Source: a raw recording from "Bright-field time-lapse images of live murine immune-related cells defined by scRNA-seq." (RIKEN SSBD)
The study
The depositors filmed single live mouse cells without labels, then isolated each with an automated cell picker and profiled it by single-cell RNA sequencing, which gave its type. One set covers three cell lines (T cell, leukemia, hematopoietic progenitor); the other covers primary blood CD4+ T, CD8+ T and B cells.

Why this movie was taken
It is one of many recordings in a collection pairing bright-field movies with sequencing-defined cell types; it was not chosen for any event. It shows one cell assigned to the T cell line, apparently imaged in a mixture of the three lines (inferred from the file name). Greyscale transmitted light, one focal plane, Nikon Ti2-E, 20x objective; brightness is optical contrast and depends on focus, not a reporter. 30 frames, 1 min apart, 0 to 29 min. The field is a 32 x 32 µm crop, enlarged 4x from 100 x 100 px (0.08 µm per pixel as shown; real sampling 0.32 µm), with fixed contrast and no frames dropped or averaged. No scale bar or clock is visible in the two frames supplied. The crop appears re-centred on the cell in each frame (inferred), so travel cannot be read. No treatment is recorded; medium, temperature and substrate are unknown.

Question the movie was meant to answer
No specific question is stated for this movie. What do the outline, size and internal texture of this cell look like, and do they change over 29 min?

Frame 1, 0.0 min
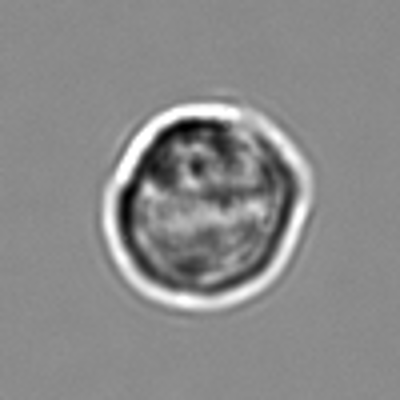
This is a single mouse T-line lymphocyte, a type assigned afterwards by single-cell RNA sequencing. Such a cell is mostly nucleus, with a thin layer of cytoplasm holding mitochondria and vesicles. Under the membrane, an actomyosin cortex pulls the surface toward a sphere. Where that cortex weakens or actin polymerises locally, lymphocytes in general push out blebs, ruffles or a leading edge, and polarise. The recording pairs half an hour of such behaviour with the cell's transcriptome; nothing is known to have been added.

At the start the cell is rounded and unpolarised, with no uropod or spread lamella, so cortical tension seems to dominate over adhesion. It is about 14 to 16 µm across, well above a resting blood T cell (roughly 6 to 7 µm) and in keeping with a growing, cycling line. The outline is not a perfect circle: it has a blunt corner on one flank, a small step on the opposite flank and a break in the refractile rim, perhaps shallow bulges where the cortex is uneven. The continuous edge and structured interior suggest an intact cell. One half holds coarse, high-contrast bodies, probably organelles or vesicles, and the other is smoother, possibly over the nucleus, but without a label or a clear nuclear envelope I cannot assign either, or the cell-cycle stage.

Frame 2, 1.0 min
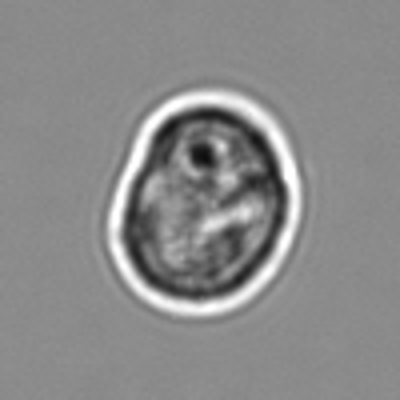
Within a minute the cell goes from nearly round to egg-shaped, so its cortex is not static. It lengthens by about 10% along one axis and narrows across the other with little change in projected area, which fits redistribution of contents rather than swelling. The coarse-textured half forms the narrower end, with a shallow waist on one flank. Probably actomyosin tension is higher around that flank and cytoplasm is pushed toward the poles, an early, possibly reversible, polarisation. A loosely attached cell rolling to show a different profile could look similar. The blunt corner and the break in the rim have gone, so those irregularities were short-lived.

Inside, a compact body about 2 µm across now stands out in the narrow end, perhaps a vacuole, lysosome or lipid droplet. It was probably the smaller dark spot seen before, and a focus shift could explain its apparent growth. The band between the two halves now lies obliquely, so the contents have rearranged or turned; it could be a nuclear fold or edge, but I cannot tell.

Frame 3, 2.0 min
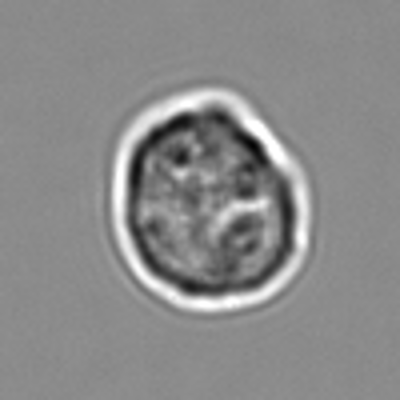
The cell reshapes its surface again instead of building on the axis it had a minute ago. The flank that carried the shallow waist has bulged outward by roughly 1.5 µm, and a flat, slightly indented facet has appeared on the opposite flank, running from a blunt corner at the former narrow end to a small shoulder. This weakens the early-polarisation reading: the egg shape did not develop into a stable front and rear. Probably actomyosin tension shifts from patch to patch, drawing one side in while cytoplasm pushes out where the cortex yields. The size is little changed, so swelling is still not indicated.

The compact body now looks smaller and fainter and lies nearer the bulging flank, so it moved or left focus; its earlier size was probably partly optical. The oblique band stays in the same region but curves around a rounded area with dark spots, perhaps a nuclear lobe or vesicle cluster. Its persistence argues against a large in-plane turn, though a partial roll remains possible.

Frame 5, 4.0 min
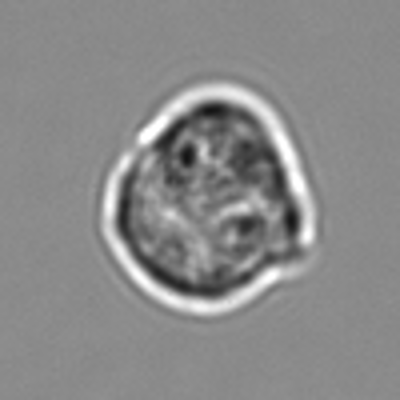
The cell abandons one surface deformation and makes a sharper one elsewhere, so its cortex keeps remodelling without a settled front and rear. The flattened facet lasts through 3 min, then rounds out by 4 min as the cell becomes pear-shaped, its coarse-textured end again the narrower one. It widens by about 11% and its projected area rises by 7 to 10%, which flattening or tilting could explain without any volume gain. In that last minute, a pointed corner about 1 to 2 µm long appears on the same side but further round, with a concave flank beside it and a weak, open rim at its tip. A bleb inflated by pressure would usually be rounder, so this is more probably a thin actin-driven ruffle or a spot where membrane is held to the substrate while the neighbouring cortex contracts. A notch also breaks the opposite flank, perhaps a local indentation or the edge of a shallow bulge.

The compact body stays in the same region, darkening at 3 min and then shrinking, while the band fades and returns. These are therefore most likely persistent structures passing through focus as the cell tilts or changes height, and the body's earlier fading was probably mostly optical.

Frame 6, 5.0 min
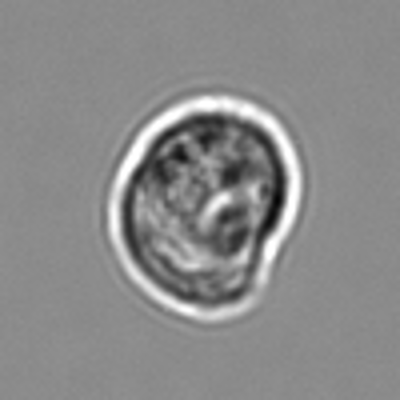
The cell withdraws the pointed corner within a minute and leaves a smooth, shallow indentation where the corner and its concave flank had been. That flank now lies up to about 2 µm further in, but the dent itself is only about 0.4 µm deep. The rest of the outline rounds out, and the opposite notch closes. Probably the corner lost its actin support or let go of the substrate, and actomyosin drew the membrane in. Its sharp shape and quick loss fit a short-lived ruffle or attachment point, but do not separate the two. The cell is roughly 10% narrower and hardly changed in length, so its projected area falls by 8 to 9%, back to what it was at 3 min. Retraction with some rounding upward explains this without volume loss, though a tilt could contribute.

Inside, the rounded area beside the indentation stays in place, while its curved border sharpens and turns more oblique. It could be a nuclear lobe or fold pressed by the inward-moving cortex, or a vesicle-rich region. Several dark bodies now lie where one stood out, probably organelles shifting through focus rather than newly formed.

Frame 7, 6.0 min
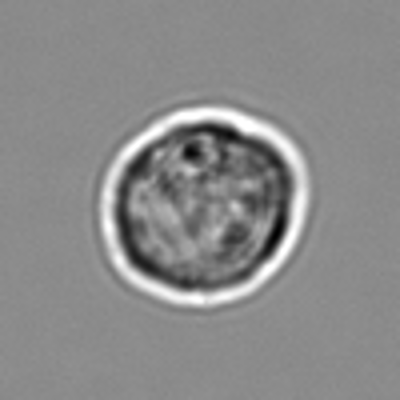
The cell relaxes its indentation and returns to a nearly round shape, so the cortex recovers within a minute from an obvious, if shallow, local deformation. It shortens by roughly 12% and widens by about 7%, and the concave flank fills out to a nearly straight edge. Projected area changes little, which fits cytoplasm refilling the flank as cortical tension evens out; a roll that turns the dent out of profile could look similar. The outline keeps flattened stretches and gains a small kink at the coarse-textured end, so the surface is still uneven, with no front or rear.

Inside, the curved border is lost as the dent opens, leaving a dark patch in the same place. That loss fits a fold, in the nucleus or cell surface, held by the deformation, but the border has faded before, so defocus remains possible. One dark body, about 1.5 µm across, now stands out near the kink, probably one of the earlier organelles coming into focus.

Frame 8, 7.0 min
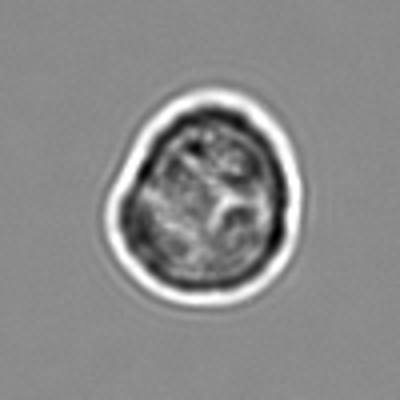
The cell elongates again, returning within a minute to an egg shape like the one at 1 min, so its nearly round form was only a pause. Its coarse-textured end narrows and extends, lengthening the cell by about 10% while its width falls about 5%. One flank gains a shallow waist and the other a slight dent, with little change in projected area. Probably cortical actomyosin tightens around these flanks and pushes cytoplasm toward the coarse end. That end was also the narrower one at 1 and 4 min, which hints at a bias there but not yet a stable polarity, since it broadens again in between; a tilt could contribute.

The curved border around the rounded area returns sharply, now joined to an oblique line that runs toward the dark body. Because no comparable dent is present, this weakens my 6 min suggestion that the deformation created the fold; a persistent boundary moving through focus is more likely. The branching lines could be clefts between nuclear lobes, but could equally be cytoplasm between organelle clusters or creases in the cell surface.

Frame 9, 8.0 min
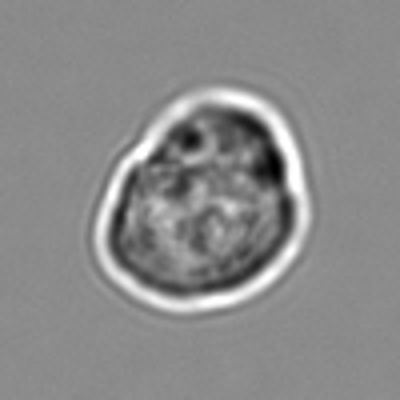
The cell becomes more pear-shaped, with a narrow cap at the coarse-textured end and a broader body. The body widens by roughly 10%, most of all obliquely, while the length along the earlier egg axis rises only about 3%, so projected area rises by about 10%. Flattening or spreading of that half could explain this without any volume gain, as could a tilt. The waist sharpens into a step about 2 µm nearer the cap, and the opposite flank turns in slightly at a similar level. Probably an actomyosin-rich band tightens between cap and body while the cortex yields below it. The coarse end has now stayed narrow for two frames, which modestly strengthens the case for a bias there, but there is still no clear front or rear.

The dark body stays in the cap, now rounder with a pale surround, as expected of a refractile vesicle or droplet shifting in focus. A dense patch appears under the cap's opposite flank, perhaps thickened cytoplasm or a surface fold. The branching lines give way to fine granularity, so the contents have turned or shifted in focus, and nuclear clefts remain unproven.

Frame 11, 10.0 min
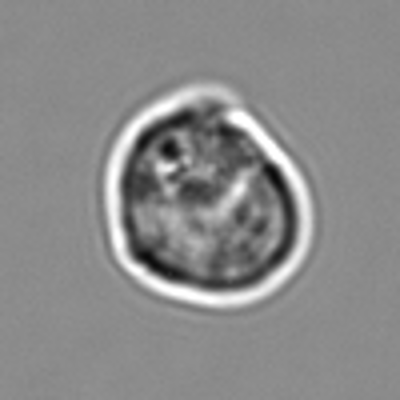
The cell gives up its pear shape and then pushes out a small protrusion at the coarse-textured end. By 9 min it has narrowed by about 7%, and the step on one flank has smoothed into an even oval, so any contractile band between cap and body was short-lived. In the next minute, a low dome about 3 µm wide appears at the tip, ending abruptly at a shoulder where the rim breaks, and the flank beyond flattens. Probably the cortex gave way locally and cytoplasm entered a small bleb while the neighbouring cortex tightened. The weak rim also allows a thin actin ruffle or a surface fold. Another deformation at this end modestly supports a bias there, not a stable front.

The dark body looks large and smeared at 9 min and compact again at 10 min, alongside a bright spot, as a refractile organelle shifting in focus would. A bright oblique line now runs inward from the flattened flank, perhaps a surface crease or the earlier boundary at another focus; a nuclear cleft remains unproven.

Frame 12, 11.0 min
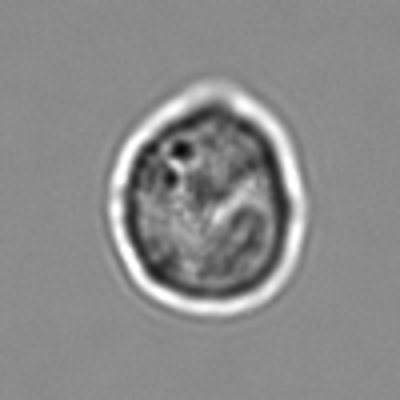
The cell merges its small protrusion into a tapered tip and lengthens again, becoming about 5% longer and 5% narrower with little change in projected area. The abrupt shoulder is gone and both flanks now slope smoothly into the tip, where the rim is still weak but continuous. Probably the cortex re-formed or evened out beneath a small bleb while the flanks tightened and pushed cytoplasm toward both poles; a ruffle or fold turning in profile remains possible. The coarse end is deformed yet again, which supports a bias there, but one minute's persistence is not a stable front. A faint corner on one flank may mark another uneven patch of cortex.

The bright oblique line stays in place although the flattened flank has filled out, which weakens my suggestion of a crease made by that flattening. A curved dark border returns beside it, favouring a lasting internal boundary, still not proven nuclear. A second dark body, about 1 µm across, now sharpens beside the first, probably an existing organelle entering focus.

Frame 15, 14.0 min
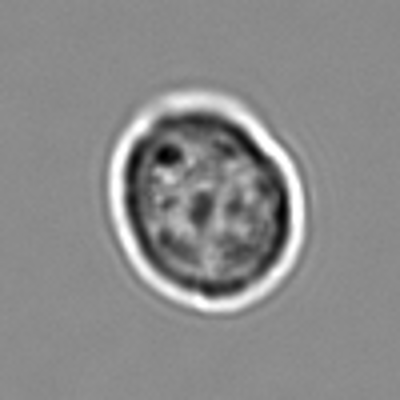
The cell gives up its tapered tip and redistributes its deformation around the surface, so no front or rear forms. At 12 min the tip blunts while both flanks turn angular and the opposite pole narrows. By 13 min the cell is nearly round, about 6% shorter than at 11 min, with a break in the rim and a flattened shoulder at the coarse end. At 14 min it is a slanted oval with a shallow dent beside a broad cap. Probably cortical tension shifts from patch to patch, with cytoplasm filling areas that yield; tilting could contribute. Involvement of the flanks and opposite pole weakens the coarse-end bias.

The main dark body keeps its place, arguing against a large in-plane turn, while its smaller neighbour fades. The bright line curves, steepens, then breaks up among dark patches, so my "lasting boundary" was too firm. A central patch about 2 µm across appears at 13 min and is still near the centre at 14 min; it could be a nucleolus or a cytoplasmic cluster.

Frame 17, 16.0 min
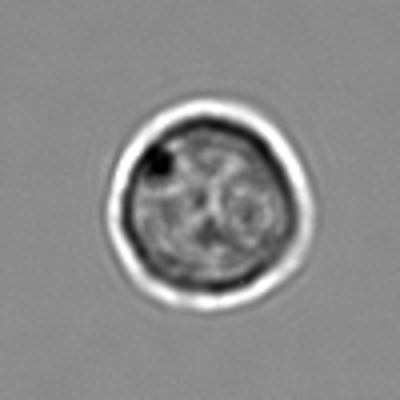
The cell fills out its dent and rounds up again, so this deformation, too, fails to become a front or rear. At 15 min the dent is already a shallow, flattened flank, while the opposite flank bulges into a blunt shoulder with a weak rim. By 16 min both have smoothed into a rounded triangle, about 5% shorter and 7% wider than at 14 min. Probably cortical tension evens out and cytoplasm refills the flank; a tilt could contribute. A faint corner with a weak rim near the broad pole suggests another patch of uneven cortex.

The dark body shrinks, then looks larger and lies against the cortex, about 1 µm further out; an organelle moving outward, or the cell tilting, fits, with focus exaggerating its size. Branching bright lines return between rounded regions, one with a dark centre. Nuclear lobes with nucleoli are possible, but so are organelle clusters. The central patch changes position and shape, so it may not be a single structure.

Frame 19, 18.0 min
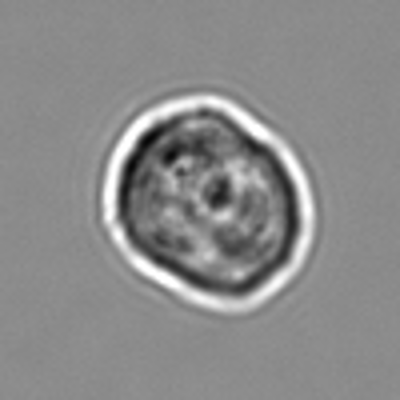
The cell again leaves its rounded state, drawing in two opposite flanks while cytoplasm is probably pushed toward the ends between them. At 17 min one flank flattens into a long facet, and a low bulge about 3 µm wide, with a weak rim, appears near the earlier faint corner. By 18 min the bulge has smoothed into the outline, the facet remains and a shallow dent forms opposite it, leaving the cell about 7% narrower there than at 16 min and about 8% longer at right angles. This suggests a small bleb where the cortex yielded, then tension on both sides; a ruffle or a tilt remains possible. No front or rear emerges.

The dark body flattens along the cortex, then shrinks and lies 1 to 1.5 µm further inward than at 16 min, so its earlier outward shift was not sustained and probably came from tilt or focus. A dark patch strengthens within one rounded region at 17 min; a minute later a pale-ringed body about 2 µm across stands nearer the centre. It could be that patch displaced by a partial roll, or another structure entering focus; a nucleolus is unproven.

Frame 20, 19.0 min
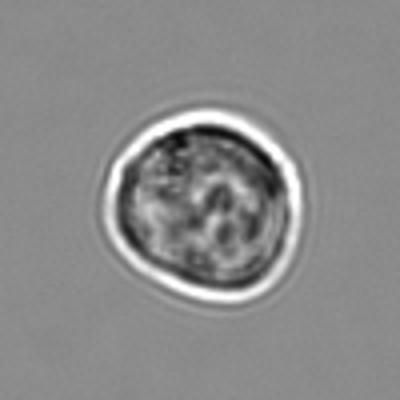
The cell becomes more compact within a minute, drawing in its long ends while the shallow dent fills out into a smooth dome. It shortens by roughly 10% along the long axis but narrows only slightly across it, so projected area falls by about 10 to 15%. Probably cortical tension spreads more evenly and the cell rounds upward; tilt or focus could contribute, so this is not evidence of volume loss. The facet opposite the former dent remains, as do small corners on two flanks. Beside one corner, a pale strip under a weakened inner rim could be a shallow bleb or ruffle, so the cortex is still uneven, without a front or rear.

The main dark body now touches the cortex as the edge moves in, fitting compression or tilt. The pale-ringed central body keeps its place but opens into an arch, with two dark ovals nearby. Several nucleoli could look like this, but the rapid change of form fits stacked structures crossing focus equally well.

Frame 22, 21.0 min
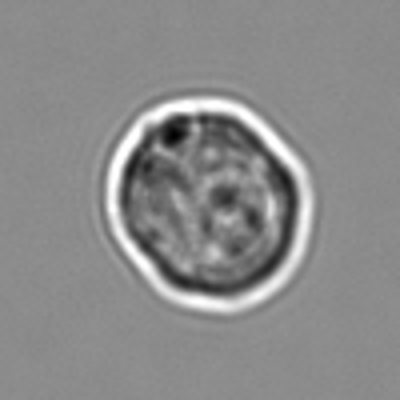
The cell pushes out its clearest protrusion so far and withdraws it within about a minute. At 20 min, a flank beside one of the earlier corners opens into a thin, mottled flap about 5 µm wide and 2 µm long, without the bright refractile rim. Its low, ragged profile favours an actin-driven ruffle or small lamella, though a flattened bleb has a similar lifetime. A smaller weak-rimmed corner appears on the roughly opposite flank, so again no single front is set. By 21 min both have gone, leaving a continuous edge with flat facets, probably pulled in by actomyosin. The cell is roughly 10 to 15% larger in projection than at 19 min, which supports the view that its compaction was not lasting volume loss.

The main dark body sharpens with a smaller neighbour, then looks broader against the cortex, probably through focus. Several dark spots regroup in the rounded region; nucleoli or chromocentres, prominent in mouse nuclei, are plausible but unproven.

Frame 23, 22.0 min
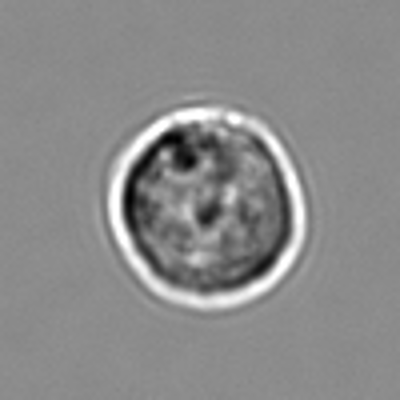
The cell rounds up again, pulling in most along its longer dimension. It shortens by roughly 8 to 9%, while its width at right angles hardly changes, so projected area falls by around 10%, undoing the enlargement seen at 21 min. The long facet and the shallow dent roughly opposite it even out into gentler curves. Probably cortical tension evens out and the cell rises into a more spherical shape; tilt or focus could contribute, and reversal of the earlier compaction argues against volume loss. A small bead in the rim near the coarse-textured end, with weak contrast beneath it, may be a tiny ruffle or bleb, so the cortex is still uneven.

The main dark body lies about 1 to 1.5 µm further from the cortex, with a dark crescent left at the edge, while a dark central patch now stands 1 to 2 µm from where the most prominent spot in the rounded region had been. If they are the same structures, their broadly similar shift suggests a partial roll rather than independent transport. The neighbouring spots fade, so nucleoli or chromocentres remain unproven.

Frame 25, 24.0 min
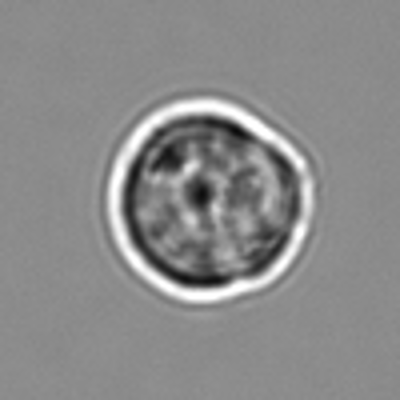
The cell pushes out a broader protrusion than at 20 min, then largely remodels it within a minute, so protrusion recurs without setting a front. At 23 min the flank away from the coarse-textured end opens into a layered cap about 7 µm wide and 2 µm deep. Its refractile rim stops abruptly at one edge and breaks into beads at the other. By 24 min a low bulge remains between a corner and a small notch, with a thinner but continuous rim, and the neighbouring flank is flattened. Probably actin drove a ruffle or lamella there, then actomyosin drew it in; a bleb rebuilding its cortex fits the smooth remnant equally well.

A pale-ringed dark body stands about 2 µm nearer the protrusion at 23 min and back near the centre at 24 min. If it is one structure, the contents probably shifted with the deformation. The main dark body fades and returns without clearly following, so the partial roll suggested at 22 min is less secure; different structures crossing focus remain possible.

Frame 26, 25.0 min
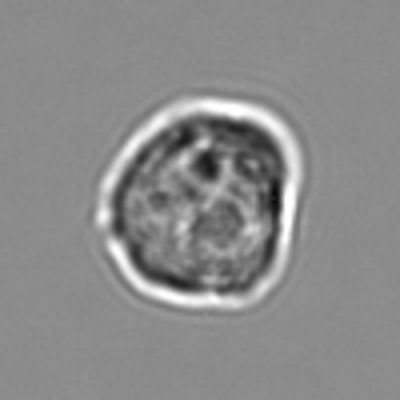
The cell draws in the remnant of its protrusion and deforms on the other side, so this flank also fails to become a lasting front. The low bulge, its corner and its notch give way to a long facet with a very slight inward curve. Roughly opposite, a beaded corner and a step break the rim, perhaps a small ruffle or shallow bleb. Probably actomyosin flattens one flank while cytoplasm presses where the cortex yields. Projected area rises by about 5% for a second minute and is back at its 21 min level, so the reduction at 22 min was also reversible; flattening or tilting fits better than true swelling.

The main dark body, its bright neighbour, and the central dark body all seem to lie about 2 µm further toward the coarse-textured end, the main body now pressed thin against the cortex. If they are the same structures, this shared shift revives the partial roll that I called less secure at 24 min, and a roll could also have turned the bulge out of profile. A grey, rounded region about 4 µm across now stands out beneath a bright line. It may be a nuclear lobe or an organelle cluster coming into focus.

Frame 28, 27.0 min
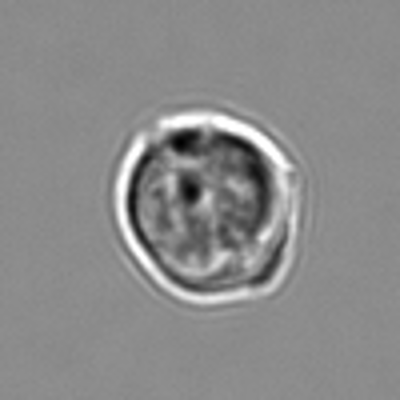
The cell contracts and, in the same minute, pushes out a smooth pocket, the clearest bleb-like form so far. At 26 min its projected area is about 5% smaller, and the slight inward curve has become a distinct dent. On the opposite side the beaded corner has smoothed out, but a weak-rimmed lip about 3 µm wide opens further from the coarse end, probably a small ruffle or bleb; a minute later it is gone. By 27 min projected area has fallen by a further 13%. The cell is about 17% narrower on one axis but slightly longer toward the formerly dented flank, which carries a crescent about 8 to 10 µm long and 2 µm deep. A thin outer rim encloses it, and an inner bright line probably marks the former edge. This fits contraction raising internal pressure until membrane lifts off the cortex; an overlapping lamella or tilt remains possible. Rounding upward could account for the smaller area. A gap in the rim at the coarse end shows another uneven patch.

The central dark body lies about 2 µm further from the coarse end, while the main body stays against the cortex. Their diverging paths weaken the simple roll that I revived at 25 min. The grey rounded region loses its outline, so a nuclear lobe remains unproven.

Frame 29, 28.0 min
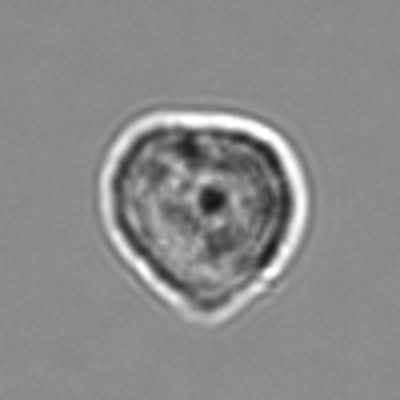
The cell reverses its contraction and reshapes at the pole opposite the coarse end, so the pocket does not become a lasting front. Projected area recovers by about 16%, to its 26 min level, which supports rounding upward rather than volume loss at 27 min. The pocket's thin outer rim and inner line give way to one thick, continuous edge, with only a small bead and step left near its lower end. Probably a cortex re-formed under the lifted membrane and cytoplasm filled part of the pocket, as in bleb recovery; a lamella being pulled in or a tilt remains possible. Beyond it, two flattened flanks now converge on a blunt point with a weaker rim, where cytoplasm may be pressing a yielding cortex. The gap at the coarse end has closed.

The central dark body is larger, pale-ringed and about 2 µm nearer the former pocket, while the main body fades but stays near the cortex. Contents may have followed the refilling, though focus could explain the size change.

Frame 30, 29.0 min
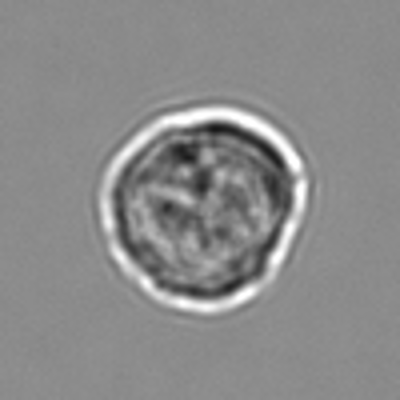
The cell rounds up once more, ending the recording without a stable front or rear. The blunt point opposite the coarse end draws in and the flattened flanks beside it become gently convex, shortening the cell by about 3% with almost no change in width or projected area. Cortical tension probably evened out while cytoplasm refilled the flanks; a tilt could contribute. The former pocket's bead and step fade, but its flank now runs nearly straight from a small corner with a break in the rim, so the cortex is still uneven.

The main dark body stays near the cortex beside its bright neighbour. The pale-ringed central body gives way to a fainter, elongated patch roughly 1.5 to 2 µm toward the coarse end, and an oblique bright line reappears. Such a quick change suits rolling or refocusing better than a fixed nucleolus.

Over 29 min, the cell repeatedly deforms and recovers, usually within one to three minutes, with no lasting size change. It therefore appears intact and active, but its nuclear layout and cell-cycle stage remain unresolved.

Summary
This T-line lymphocyte stays rounded by balancing cortical tension against internal pressure, and it deforms where that balance fails locally. Actomyosin contraction, actin polymerisation and cytoplasmic flow probably drive the changes, although no molecule was labelled. It begins rounded but uneven (0 min), becomes egg-shaped (1 min), then makes and withdraws a pointed corner (4 to 5 min). It rounds up at 6 min, turns pear-shaped by 8 min and forms a small dome at the tip (10 min). A dent at 14 min fills by 16 min. Later protrusions are larger: a thin, ruffle-like flap (20 min), a layered cap (23 min) and a smooth, bleb-like pocket (27 min), each largely remodelled within a minute. Projected area rises by roughly 10% at 4 and 8 min and dips by 10 to 14% at 19, 22 and 27 min, recovering from the dips by 21, 25 and 28 min. The refractile rim also thins at the two deepest dips (19 and 27 min), so rounding upward, tilting or a focus change is more likely than volume loss. At 29 min the cell is again nearly round, with no lasting front or rear.

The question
The movie answers this partly. Outline and projected size are clear: the cell is about 14 to 16 µm across and keeps a mostly continuous edge that alternates between round, oval and dented (0, 6, 14, 22 and 29 min). Its shape changes from minute to minute, but it ends at the projected size it began with. The rim is weak over more of the outline in the last five frames (11 to 20%, against 8% or less before 20 min), from more protrusion or a focus drift. Internal texture also changes: the coarse and smooth halves are clear at 0 min and again at 10 to 11 min but much less distinct later, while a dark body recurs on the same side, about 4 µm inside the edge at first and mostly within 1 to 3 µm of it after 8 min. One focal plane cannot separate true rearrangement from rolling or refocusing, so nuclear layout and cell-cycle stage remain unanswered. Travel cannot be read from a re-centred crop.

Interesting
1. The cell keeps deforming without polarising, with protrusions on several flanks. Two other T-line cells in this collection do the same, with projected area also shifting by about 4% in a typical minute, while a leukemia-line cell from another plate repeatedly shows a ruffled front and a knob-like tail. The rounded state may therefore belong to this line, through weak adhesion or lack of a cue it can read. I am confident of the pattern, not its cause, and the comparison is only four cells. Filming on ICAM-1 with and without chemokine, with labelled actin and myosin, would test this.

2. Protrusions look like two kinds: a ragged flap (20 min) and a smooth pocket formed as projected area falls (27 min). These could be a ruffle and a pressure-driven bleb; confidence is low to moderate. Blebs generally expand in 10 to 30 s and retract over 1 to 2 min (PMC4632591), so one frame a minute misses their growth. Membrane and F-actin imaging every few seconds, with Arp2/3 or myosin II inhibition, would separate them.

3. A dark body stays on one side of the cell (6, 14, 22 and 29 min), swinging through only about 40° around the centre and back, so large, sustained in-plane rotation is unlikely. It could be a lysosome, lipid droplet or vacuole, perhaps held near the centrosome. I am fairly sure it persists, but unsure what it is. Z-stacks with lysosome, lipid, DNA and centrosome markers would identify it.

